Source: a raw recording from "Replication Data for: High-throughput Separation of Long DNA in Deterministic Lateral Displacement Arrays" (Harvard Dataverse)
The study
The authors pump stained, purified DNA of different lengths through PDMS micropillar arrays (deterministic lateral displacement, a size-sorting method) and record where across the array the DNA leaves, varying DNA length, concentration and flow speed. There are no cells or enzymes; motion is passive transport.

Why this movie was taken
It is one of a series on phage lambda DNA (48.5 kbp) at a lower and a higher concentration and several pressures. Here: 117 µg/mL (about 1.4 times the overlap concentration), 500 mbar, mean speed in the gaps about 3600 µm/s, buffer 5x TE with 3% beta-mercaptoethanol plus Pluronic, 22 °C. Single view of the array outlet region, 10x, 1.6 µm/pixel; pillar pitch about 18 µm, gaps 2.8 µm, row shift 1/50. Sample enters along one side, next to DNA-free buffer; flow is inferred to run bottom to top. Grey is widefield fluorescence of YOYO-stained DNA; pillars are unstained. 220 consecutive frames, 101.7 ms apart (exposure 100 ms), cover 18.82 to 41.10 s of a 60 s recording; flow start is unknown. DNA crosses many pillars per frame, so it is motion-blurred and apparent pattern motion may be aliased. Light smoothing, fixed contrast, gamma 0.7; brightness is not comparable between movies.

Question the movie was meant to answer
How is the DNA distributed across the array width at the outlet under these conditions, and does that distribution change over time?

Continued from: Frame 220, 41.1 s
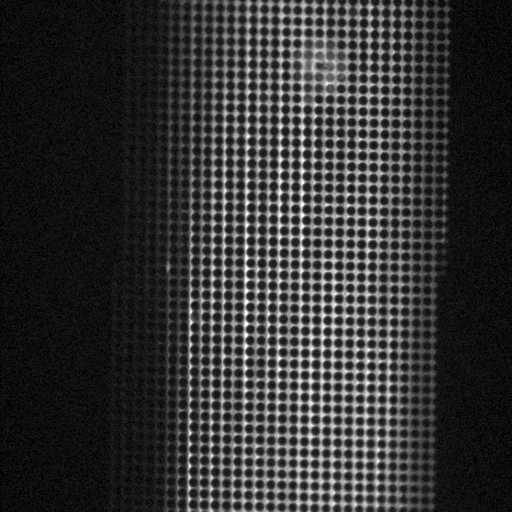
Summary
Stained lambda DNA passively threads a tilted pillar lattice meant to sort by size. Just above overlap the coils begin to interpenetrate, and at this speed the gaps should stretch them faster than they relax, so they probably do not behave as rigid spheres.

From 18.8 s, DNA already fills more than twenty columns, thinning over six or seven columns toward the sample-side wall and fading toward buffer. This envelope holds to 41.1 s, while DNA-rich lanes within it come and go. Lanes travel at about 1.6 mm/s in the core and 1.9 mm/s near the buffer, replacing the visible liquid in about half a second, so most changes are arriving batches. Some are oblique, enriching the core just before the flank. Supply alternates between flank-rich, core-rich and even phases; lanes can persist when one column is refed.

The fluctuations depend on flow speed. The same solution at 10 mbar is steady (under 1%), at 100 mbar it already varies by about 8%, and here by about 10%. That suits elastic instability: in related arrays, DNA at about four times overlap forms concentration waves that grow with flow speed and disturb this kind of sorting [PMC10893274]. Dilute DNA at 1000 mbar also varies by about 13%, so bulk overlap may not be required, and uneven feeding at high pressure is not excluded.

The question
The movie answers this clearly for the short term. At the outlet, DNA spreads across about 19 columns at half maximum (varying by about one), richest some ten columns from the sample-side wall. Its mean position varies by only about 0.2 column, with no trend over 22 s, but the profile inside changes within tenths of a second. Compare 18.8 s (one rich flank lane), 24.9 s (oblique core plus incoming flank lane), 29.6 s (thin core lanes), 36.3 s (split) and 41.1 s (several buffer-side core lanes). This stream is about twice as wide as the same solution's at 10 or 100 mbar (9–10 columns), and far wider than dilute DNA's at 1000 or 2000 mbar (5–7 columns beside the sample-side wall).

It only partly addresses why. Without an inlet view, neither net displacement nor the cause can be established, and start-up is not covered.

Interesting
1. Rich flank lanes and depleted neighbouring columns recur irregularly in similar places (for example 26.0, 33.4, 36.3, 38.9 s). This could mean overlapping DNA has a favoured upstream pattern, or that a feed irregularity repeats. Recurrence: fairly sure; cause: unsure. Test by imaging inlet and mid-array together at higher frame rate, with dye-only and dilute controls at 500 mbar.

2. The anchored bright patch is probably a fixed lattice defect or obstruction lit by passing DNA. It sits in the same place at 10 and 100 mbar, and its brightness follows the DNA just upstream 0.1 s later, as in clear columns. Brief arcs round a neighbouring pillar (33.9, 38.9 s) could still be soft trapped DNA. Moderately sure. Test with brightfield, high magnification and stopped flow.

3. Two rare bright objects follow single columns along the DNA-poor edge (about 19.1–19.4 and 21.6–21.9 s). They are probably DNA aggregates bumped fully across. They move at about 2.5 mm/s, then about 4 mm/s once their column is the outermost, faster than the DNA-rich stream, which suggests that DNA slows the liquid it fills. Speed: sure; identity: unsure. Test by tracking them along the array with short exposures, and by filtering or DNase-treating the sample.

